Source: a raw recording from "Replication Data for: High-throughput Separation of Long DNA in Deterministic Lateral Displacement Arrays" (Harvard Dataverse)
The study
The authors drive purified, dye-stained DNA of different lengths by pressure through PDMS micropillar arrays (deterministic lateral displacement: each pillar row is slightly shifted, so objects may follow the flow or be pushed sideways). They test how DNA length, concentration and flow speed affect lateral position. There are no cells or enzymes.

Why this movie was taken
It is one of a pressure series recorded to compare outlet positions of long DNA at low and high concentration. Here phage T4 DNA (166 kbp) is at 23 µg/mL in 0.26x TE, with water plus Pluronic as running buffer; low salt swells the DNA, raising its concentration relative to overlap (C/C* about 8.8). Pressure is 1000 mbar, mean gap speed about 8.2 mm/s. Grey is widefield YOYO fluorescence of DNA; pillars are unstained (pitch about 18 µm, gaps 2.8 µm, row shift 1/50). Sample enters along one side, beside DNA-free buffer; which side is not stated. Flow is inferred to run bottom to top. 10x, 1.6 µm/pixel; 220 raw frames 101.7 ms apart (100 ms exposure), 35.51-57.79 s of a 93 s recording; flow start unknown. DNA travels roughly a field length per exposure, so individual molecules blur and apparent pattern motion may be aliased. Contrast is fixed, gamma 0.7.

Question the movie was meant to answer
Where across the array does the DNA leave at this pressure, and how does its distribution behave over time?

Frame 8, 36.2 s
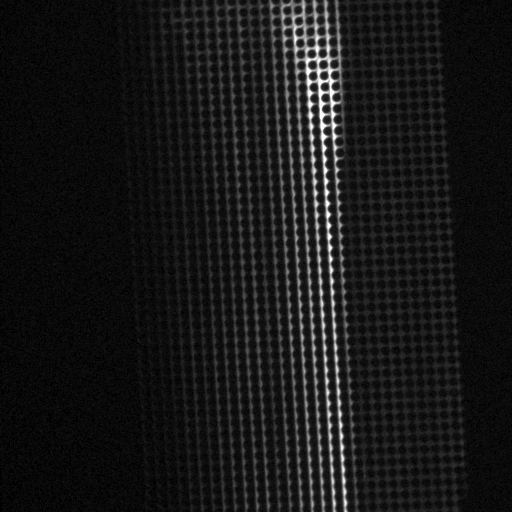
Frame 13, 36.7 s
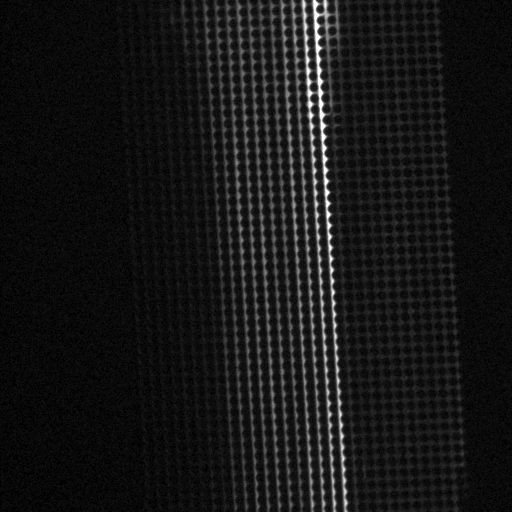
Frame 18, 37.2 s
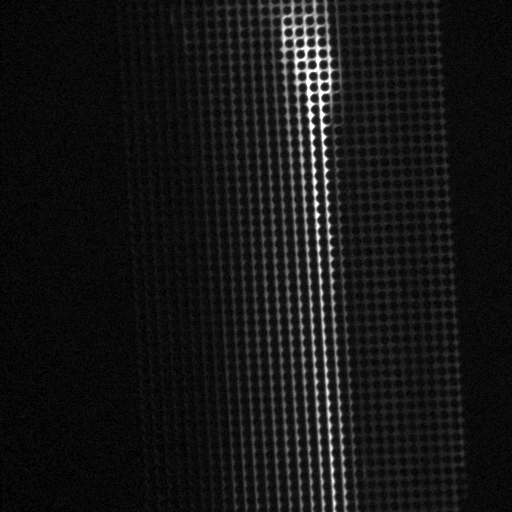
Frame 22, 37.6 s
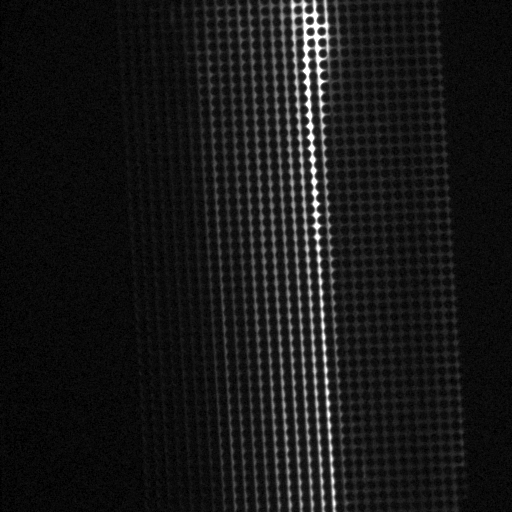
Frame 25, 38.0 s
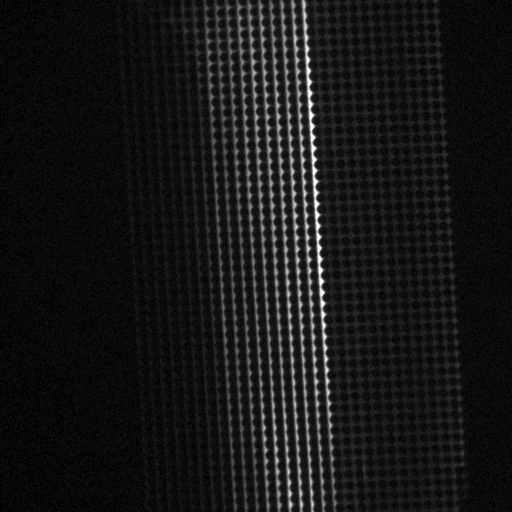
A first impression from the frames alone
Each build-up starts as an oblique patch and then gathers toward the sharp edge. At 36.1-36.2, 38.1-38.2, 47.4, 51.4, 52.6, 55.8-55.9 and 57.1 s, pocket filling lies along a similar diagonal: inner lanes fill nearest the outlet and edge-side lanes fill further upstream. In several pulses it leaves the inner lanes and condenses into a compact block beside the edge within a few tenths of a second. A repeated orientation and sweep suggests a travelling wave or diverted-flow front, which random clogging would not give. Exceptions exist: the 47.1 s event began on the edge side, so both directions may occur.

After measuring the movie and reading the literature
DNA pulses start slanted, then sweep sideways
In one movie of concentrated DNA pushed fast through tiny pillars, all 14 measurable build-ups near the exit began as a streak slanted the same way, and most then spread sideways toward the stream's sharp edge within a few tenths of a second.

Three things could not be tested: flow velocity in the pockets, a mirrored array, and a second recording at this pressure. Cause is therefore inferred; the pattern is what was measured, in 14 pulses of one movie.

Long DNA well above its overlap concentration was pushed through a sorting array at about 8 mm/s. Near the outlet, DNA repeatedly fills the sheltered pockets between successive pillars and clears again. With pockets read on a fitted lattice, 14 of 14 pulses began as a streak leaning the same way: inner lanes nearest the outlet, edge lanes further upstream (mean correlation 0.50; tilt-free surrogates 0.015±0.041). The slant was weaker at peak in 14 of 14, and weaker during decay at roughly matched brightness in 13 of 14; clipping the data to low levels changed nothing, so saturation is not the cause.

The patch centre moved toward the sharp edge in 14 of 14, by 1.2 lanes on average and only 0.05 in one. Lags give half a frame per lane, about 0.3 mm/s. A stricter per-event slope is positive in only 12 of 14, one of those about zero. The sweep is thus typical rather than universal.

Stream brightening appears upstream first and its lead shrinks toward the outlet (apparent 1.15 mm/s), which argues against blockage backing up. However, upstream the outer lanes brighten edge-first and inner pairs show no order, so one simple front does not explain everything. In 4 of 4 slower movies the outlet pockets are filled but nearly steady. Three of those have a weak static tilt of the same sign, so outlet geometry may contribute; it does not explain a slant that disappears within each pulse.

The most likely cause is a viscoelastic DNA wave. The source paper reports an undulating stream for this sample at this speed, stable streams at 53 and 630 um/s, and a wave peak near the outlet in a figure I could not see. The nearest opened paper, PMC10603618, describes oblique waves with DNA accumulating in pockets; round pillars give mirror-image orientations equally often and triangular ones select one.

What is left is a single handedness, 14 of 14 in one device, with round pillars in a row-shifted array, and a pocket front heading for what I infer is the less-displaced side (low-pressure streams lie opposite; columns lean that way). Row shift, one-sided stream and outlet geometry cannot be told apart here.

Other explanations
(a) Random clogging and release, about 3%. For: pockets fill and empty. Against: same slant in 14/14, coherent lags, upstream precursor.
(b) A fixed array or outlet boundary only, about 10% as the whole story, more likely as a contributor. For: patch always in the same top rows; static means in the 50-200 mbar movies tilt weakly the same way (0.23-0.32), 10 mbar 0.09, and the 1000 mbar mean 0.31. Against: the slant is absent at peak and in decay at matched brightness; onset lane varies 23.4-27.5.
(c) Sideways wander of the incoming stream, about 8%. Against: mean upstream centroid moves 0.1 lane or less around onset while the patch moves 1.2; the upstream edge shifts slightly the other way. For: outer upstream lanes do change in sequence.
(d) Blockage backing up from the array end, about 7%. Against: upstream brightening comes first. For: the array beyond the field is unseen, and pocket filling itself is confined to the outlet end.
(e) Display, saturation or aliasing: about 2% for the slant (visible within single frames; unchanged by clipping); speeds could be affected.

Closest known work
Nearest: PMC10603618 (RSC Adv 2023; opened, passages). Oblique DNA waves with DNA accumulating in inter-pillar vortices; about 1 Hz in one flow direction. Circular pillars give two mirror-image orientations with equal probability; triangular pillars that break lateral symmetry give one. Same: oblique waves, pocket filling, asymmetry selecting orientation. Differs: here round pillars, row-shifted array, one-sided stream, one orientation in 14/14. What is left as new is only this single handedness and the sideways pocket sweep in a row-shifted sorting array.
PMC9611613 (source; opened): same sample and instability; no slant or sweep in the text read.
PMC10893274 (Micromachines 2024; opened, passages): waves in quadratic arrays, left/right flow switching, accumulation and shedding in pillar gaps, diagonal DNA streaks; says waves interfere with DLD sorting. Differs: no row shift, waves without local bias in its quadratic array.
Lab Chip 2023, 10.1039/D2LC01051H: cited there as the earlier wave report; not found in PMC, not opened.
PMC5827740 (abstract only): viscoelastic fluid alters DLD critical size.

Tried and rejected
Separable-pattern surrogate; random pulse frames; clipping and threshold changes, and decay frames at matched brightness, to test saturation and thresholding; shifted-reference null, mean maximum 0.17, 95th percentile 0.25, against a 0.45 cut-off; stream wander.
Measurements that went against or weakened the reading: half-rise slopes negative in 2/14 and about zero in one; decay-matched centroid and slant tests fail in 1/14 each at the standard setting, and the centroid test in 3/14 with no threshold; wider pocket lag fit weak; second half of the movie weaker than the first; static same-sign tilt in three slower movies; upstream lane order opposite or absent. My earlier upstream figure of about -2 frames per lane was partly a reference-wrap effect and is withdrawn in favour of the neighbour lags. Lag planes at 50 and 200 mbar are too weakly coherent to interpret.
Processing: averaging did not create the slant, since it is scored in single frames. The excerpt (22 of 93 s), 8-bit gamma display with up to 4% saturated pixels in the patch region at peak and 100 ms exposure limit speeds and sample size.

